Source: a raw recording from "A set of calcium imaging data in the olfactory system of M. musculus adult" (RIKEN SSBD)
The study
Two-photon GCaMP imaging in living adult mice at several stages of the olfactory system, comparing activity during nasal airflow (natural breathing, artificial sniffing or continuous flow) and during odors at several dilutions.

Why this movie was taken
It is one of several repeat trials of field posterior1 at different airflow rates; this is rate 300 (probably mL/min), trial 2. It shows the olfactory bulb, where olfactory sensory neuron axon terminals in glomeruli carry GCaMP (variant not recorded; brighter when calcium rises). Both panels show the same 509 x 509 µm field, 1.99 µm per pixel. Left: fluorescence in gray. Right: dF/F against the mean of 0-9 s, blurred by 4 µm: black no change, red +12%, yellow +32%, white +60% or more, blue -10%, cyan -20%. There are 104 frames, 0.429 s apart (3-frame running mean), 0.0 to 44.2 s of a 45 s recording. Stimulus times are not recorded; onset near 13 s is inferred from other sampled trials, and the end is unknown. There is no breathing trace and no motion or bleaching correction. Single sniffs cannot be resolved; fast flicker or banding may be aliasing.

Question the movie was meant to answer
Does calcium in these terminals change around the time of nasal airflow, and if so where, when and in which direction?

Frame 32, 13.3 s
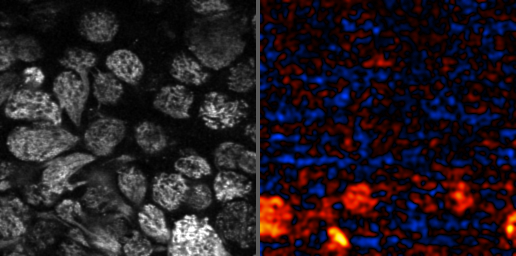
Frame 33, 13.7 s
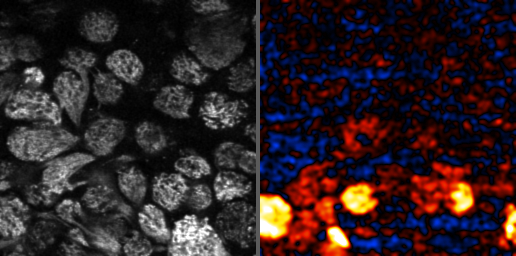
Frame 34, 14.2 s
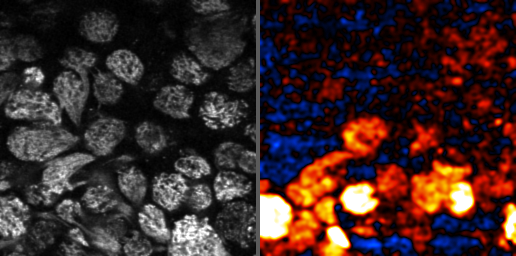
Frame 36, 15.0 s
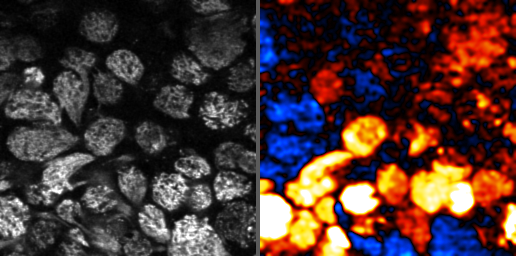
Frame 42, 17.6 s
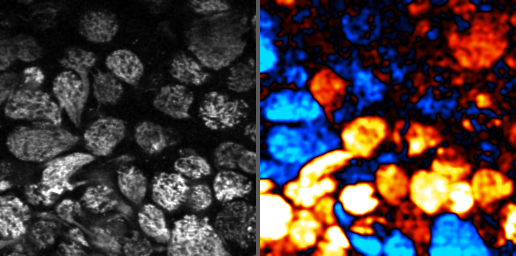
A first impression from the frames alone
Slow-rising glomeruli also hold their calcium longer, suggesting fast and slow kinds of airflow drive. Seen: at 13.7 s the small dim glomerulus is up about 40% and its coarse-meshed neighbour about 8%; the one behind the curved glomerulus is up about 33% and the curved one about 5%. Each pair shares scan rows, so scan order cannot explain the gap. Later the slow risers keep a long tail, while the fast ones adapt or fall further. Inference: fast terminals may report pressure or flow onset, while slow, lingering ones report odorant building up in and leaving the mucus. The pairing of rise and decay is not drawn out in the notes.

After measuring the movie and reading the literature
Slow-rising airflow responses also tend to fade slowly
In one patch of one mouse's olfactory bulb, nerve-terminal clusters that brightened more slowly when air flowed through the nose also tended to fade more slowly (about 7 in 10 pairwise comparisons, the same direction in six of six movies), but with clear exceptions, no two clean groups and an unknown cause.

What fails or cannot be tested comes first. No movie separates odorant from pressure, so the two-drive idea is untested. The response set does not split into two groups: one component fits half-rise better than two. The long tail, the reader's actual link, reaches only rho 0.50, p=0.06, in the four-trial average, and is significant alone in three of six movies. Plateau follows rise at 300 but not at 200 (rho -0.20). Five of ten slower regions leave little tail. The glomerulus behind the curved one rises early, yet half-falls later than the curved one's upper part.

What stands is narrower. When air flows through this mouse's nose, some glomeruli brighten earlier than others. At 13.7 s the dim glomerulus is at 39% of its own peak and its coarse neighbour at 19%; the one behind the curved glomerulus is at 36%, the curved one about 15%. The order is stable across trials and flow rates (rho 0.86-0.97).

Later risers tend to reach half-fall later: rho 0.59, p=0.021 over 15 regions in 14 glomeruli, 76 of 105 pairs ordered alike, 11 of 15 regions on the same side of both medians. The sign is the same in six of six movies, rho 0.51-0.73. These are repeats of one field, not independent samples. Counting the curved glomerulus once weakens it to 0.51, p=0.061. Correcting for response size strengthens it to 0.80, or 0.75 with 14 glomeruli. Rise in two trials predicts fall in the other two (0.50-0.69), and rise at 50 predicts fall at 300 (0.66).

Processing is an unlikely source. Clipping and gamma do not matter, drift is at most 0.3 px, and local background subtraction leaves 0.59. Identical kinetics passed through the same averaging reach the observed rho in 1.4% of simulated runs.

Saturation or high sensitivity should make early risers fall late, the reverse. Graded glomerulus-specific kinetics, plus separate adaptation and tail components, is the simplest account; this is inference. The five fastest regions keep 64-84% of peak to about 23 s, so they are not onset reporters.

The nearest paper opened, PMC6597857, already reports glomerulus-specific onset, rise and duration in these terminals for odor. What is left as new is a modest rise-fall correlation during airflow. The likely source, Iwata 2017, could not be read, so prior reporting there is unknown.

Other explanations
1. Two stimulus channels, pressure/flow onset (fast) and odorant building up in mucus (slow): about 12%. FOR: tails appear at 300, less at 200, and not in the brief response at 50. AGAINST: no two clusters (one-component fit preferred); the five fastest ROIs keep 64-84% of peak to about 23 s, so are not onset detectors; slower ROIs also respond at 50, within about 0.4 s of the fast ones; five of ten slower ROIs leave little tail. Odorant and pressure cannot be separated here.
2. Response size, saturation or sensitivity: about 10% as main cause. FOR: large responders rise earlier (rho -0.59 to -0.73), and all five fastest have peaks above 150%. AGAINST: saturation should make early risers fall late; removing peak strengthens the trend to 0.80.
3. Neuropil overlap or mixed depth: about 10%. FOR: two parts of one curved glomerulus differ; dropping one gives p=0.061. AGAINST: local background subtraction leaves rho 0.59. A ring cannot remove overlap along depth.
4. Scan, averaging, display or drift artefact: about 5%. Row-corrected; simulation of identical kinetics with real amplitudes, noise and 3-frame mean gives mean rho -0.04, and rho >=0.59 in 1.4% of 500 runs.
5. Presynaptic inhibition or neighbour suppression shaping plateau and tail: about 3% as main cause, untestable here; some neighbours fall 20-30% during flow.

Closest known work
NEAREST OPENED: PMC6597857 (opened in passages). Same: OSN terminals, GCaMP6f, glomerulus-specific onset, rise time and duration. Differs: odor, single inhalations; clean-air responses were rare. Left as new: a rise-fall correlation during sustained airflow, in one field; I saw no such test in the passages read.
PMC8059884 (opened in passages): glutamate input shows transient, slow-rising and slow-return patterns; higher concentration gives adaptation in strong responders, slowly rising responses in weak ones. Closest in repertoire; odor, not airflow, and glutamate.
PMC8578712 (opened in passages): blocking GABA-B changes gain, not inhalation-linked dynamics.
PMC6768483 (opened in passages): OSN glomerular T90 differs by region; large responses are not necessarily faster.
PMC3240484 (opened): abstract stating glomerulus-specific durations, rise times and latencies, citing Spors 2006 (PMC6674558, attempted, not open).
PMC8092659 (opened in passages): loss of NCKX4 prolongs responses with activation unchanged, so fall can be set separately from rise.
PMC13116878, PMC12506969 (opened in passages): airflow dependence and mechanosensation, no rise-fall test seen.
PMC6596515 (Wu 2017): attempted, not open.

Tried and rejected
Could the processing have made it? The movies are a 3-frame running mean of an 8-bit, gamma-adjusted, smoothed display. Averaging blurs onsets but a simulation with identical kinetics reaches the observed rho in only 1.4% of runs (one time constant assumed). Gamma and clipping: no effect on the trend. Scan order: row-time corrected and partialled. Drift at most 0.3 px. Local background: no effect. Size: partialled, trend strengthens.
Rejected: two discrete classes; plateau as a general marker (absent at 200); the 31-35 s tail as a marker. Tail ratios of responses below about 20% (tear, lower, B3) were set aside because baseline drift dominates them; 'tear' in fact rises slowly with a tail, so this does not favour the claim. ROIs were hand-drawn, and many correlations were tried without correction for multiple testing.
Not possible: raw data, filtered air, other animals, an unexcited control, the source paper.

